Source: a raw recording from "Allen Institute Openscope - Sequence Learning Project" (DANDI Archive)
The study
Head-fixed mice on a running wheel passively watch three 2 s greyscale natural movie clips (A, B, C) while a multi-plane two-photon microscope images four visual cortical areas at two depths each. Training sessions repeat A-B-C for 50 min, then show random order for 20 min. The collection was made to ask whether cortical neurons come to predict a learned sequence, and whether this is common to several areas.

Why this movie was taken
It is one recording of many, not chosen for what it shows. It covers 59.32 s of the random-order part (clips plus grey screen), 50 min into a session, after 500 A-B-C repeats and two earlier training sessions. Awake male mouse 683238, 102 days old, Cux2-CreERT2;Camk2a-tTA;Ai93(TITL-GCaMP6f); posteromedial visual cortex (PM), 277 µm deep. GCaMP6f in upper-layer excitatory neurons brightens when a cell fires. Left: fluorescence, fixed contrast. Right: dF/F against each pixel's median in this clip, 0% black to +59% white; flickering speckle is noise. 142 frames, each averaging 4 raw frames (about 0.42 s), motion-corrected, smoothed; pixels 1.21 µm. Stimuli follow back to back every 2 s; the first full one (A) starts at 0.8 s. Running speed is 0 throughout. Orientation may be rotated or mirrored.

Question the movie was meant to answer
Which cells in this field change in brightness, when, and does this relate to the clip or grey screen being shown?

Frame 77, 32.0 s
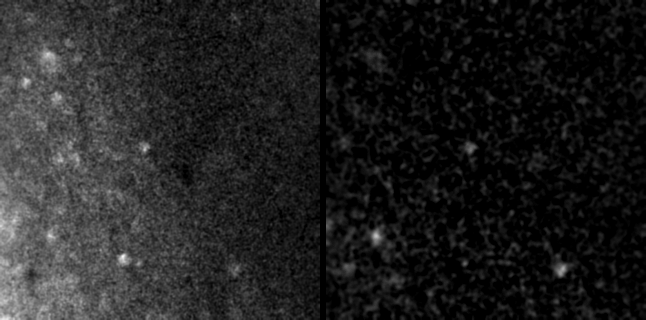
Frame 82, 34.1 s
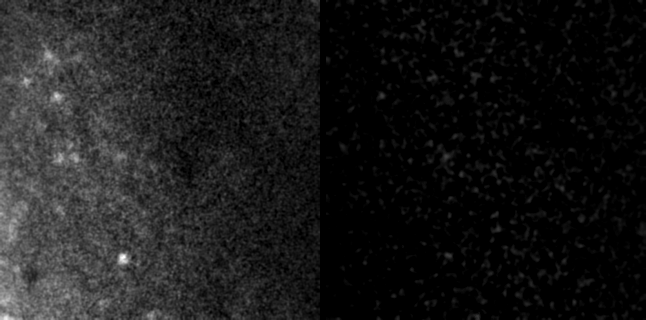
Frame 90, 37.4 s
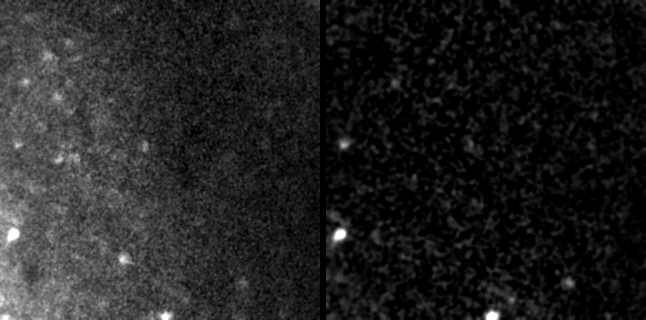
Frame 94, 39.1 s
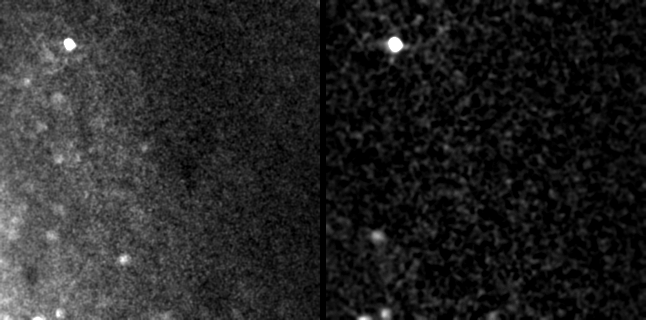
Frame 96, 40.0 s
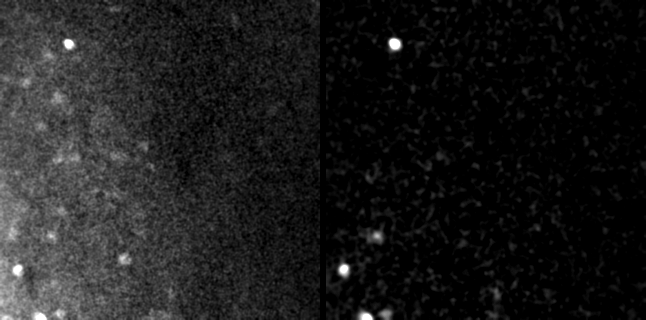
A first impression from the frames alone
One of the strongest bursts starts at the B-to-C switch of the only intact A-B-C run. Seen: the stimulus order in the notes contains one complete A-B-C triplet (34.9, 36.9, 38.9 s), and this is the only C preceded by B. The cell is already intense in the 38.7 s frame, saturated at 39.1 s and still bright at 40.4 s. It is not strong in any other C; it is weak at 15.1 and 23.6 s. Its other strong burst is near 21.9 s, in A. Inference: after 500 repeats of the sequence this could be anticipation of C, or a response gated by the correct predecessor. It could equally be late-B tuning or chance, and the 0.42 s frame straddles the boundary.

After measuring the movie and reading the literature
Burst at clip switch is not shown anticipation
One brain cell in a resting mouse fired strongly as clip C replaced clip B, but this is a single event, the same cell also burst twice during clip A, no burst followed at ten ordered B-to-C switches filmed two days earlier, and the timing is too coarse to say it fired before C began.

The tests that would decide anticipation could not be run: raw 9.5 Hz frames with exact timestamps, the other B-to-C switches of the random block, and the same day's ordered repeats. What remains is one burst, in one cell, at one B-to-C switch.

That burst is real. A small round neuron in posteromedial visual cortex of a resting mouse goes from dF/F 0.02 to 0.61 in one frame at 38.7 s and then saturates the display; noise SD is 0.05 and field shift at most 0.1 px. It is separate from its neighbour. From unsaturated pixels it is this cell's largest burst, 4.49 against 3.65 and 2.07 for the others.

The first description needs correcting. The cell has three bursts, and two start inside clip A; the one at 13.9 s was missed. The 'weak C' signals at 15.1 and 23.6 s are calcium tails of those A bursts.

Timing is unresolved. If stamps mark the start of each averaging window, firing up to about 0.1 s after C fits; if they mark the mean, firing precedes C. A constant-rate model prefers onset before C, which favours a late-B or anticipatory start, but rests on burst shape. Averaging did not make the burst, but it did make the apparent coincidence with the switch, and the short excerpt made the triplet unique.

Chance is a sufficient account, though not proven. With each of 36 cells' largest bursts shifted in time, at least one lands within 0.21 s of this switch in 23% of shuffles. Largest bursts do not gather at switches: 6 of 36, 7.6 expected. Against this, the same test on this cell alone gives P=0.02, uncorrected for post-hoc choice; within 0.3 s two cells start there, 0.52 expected, P=0.10; and two onsets precede this switch, more than the average of any other transition type here.

The same cell was found in a movie from two days earlier, in the first training session. None of ten ordered B-to-C switches has a burst, where one a quarter of the size would be found ten times of ten; one weak event falls in B. This rules out a reliable B-to-C response then. It does not test later learning.

Sparse, variable responses to repeated movies are known in mouse V1 (PMC8397750). Learned sequence timing in V1 is reported over many trials, with anticipatory-looking ramping already present before training (PMC10849505). No paper on this dataset was found.

Verdict: burst seen, description incomplete, anticipation not supported. Ordinary sparse activity or content tuning is most likely (about 90%, judged); cause untested.

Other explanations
(a) Response to late B: part of the 0.90. For: a weak event in one B of the earlier movie. Against: no onset in the other 5 B clips.
(b) Response to early C: part of the 0.90; allowed only with start stamps. Against: no onset in C at 14.8, 16.8, 22.9, 50.9, 56.9 s.
(c) Learned anticipation of C, or a C response gated by B: 0.05. For: the only B-to-C, the P=0.02 above, onset possibly before C. Against: one event, two bursts in A, no clustering at switches, chance coincidence in the field 23%. The 0 of 10 in the earlier session speaks against an innate B-to-C response, not against later learning.
(d) Arousal, pupil or whisking event, or artefact: 0.05. Running is 0 throughout; pupil and face data were not available. Motion (at most 0.1 px) and the neighbouring cell cannot make the burst.
Processing: averaging 4 raw frames into 0.42 s cannot create the burst, but it does create the apparent coincidence with the switch. The 59 s excerpt leaves only one B-to-C and so creates the 'only intact triplet' uniqueness. Display clipping hides that the bursts differ in size. The projection is a single plane, so a cell above or below is possible but the compact soma makes it unlikely (inference).

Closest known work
Nearest: PMC8397750 (opened by passages): repeated natural movies in mouse V1 L2/3 give sparse, episodic single-cell responses with high trial-to-trial variability and gain that changes over weeks. Same: sparse bursts, varying between repeats. Differs: V1, GCaMP6s, no sequence manipulation. What is left as new: nothing established; only one burst in PM near a switch.
PMC10849505 (opened by passages): mouse V1 L2/3, multi-day ABCD sequence; more activity when an expected element is omitted and a bias to predictive stimulus-locked activity. Ramping before the next sequence was already present at baseline and did not change significantly with training. Differs: V1, short sequence, many trials and cells.
PMC12803279 (opened by passages): global sequence context modulates V1 responses in an oddball design. Differs: oriented stimuli, deviance rather than anticipation.

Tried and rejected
Sub-frame onset by forward model and non-negative deconvolution: ambiguous, because the stamp convention is unknown and the result depends on burst shape. Looked for a screen-light step to calibrate stamps: dark-region brightness differs between clips (A -8.0, B +9.5, SE about 2.5 raw units) but not grey from C (2.2 and 1.7), so it cannot be separated from neuropil activity and was not used. Halo-pixel amplitude: too noisy (SD 28), replaced by the template fit. Field-level onset tally over six movies: too few intact triplets; AM (rec_16014746) gave no detected cells. Simple core dF/F for ranking bursts: compressed by the 8-bit ceiling.

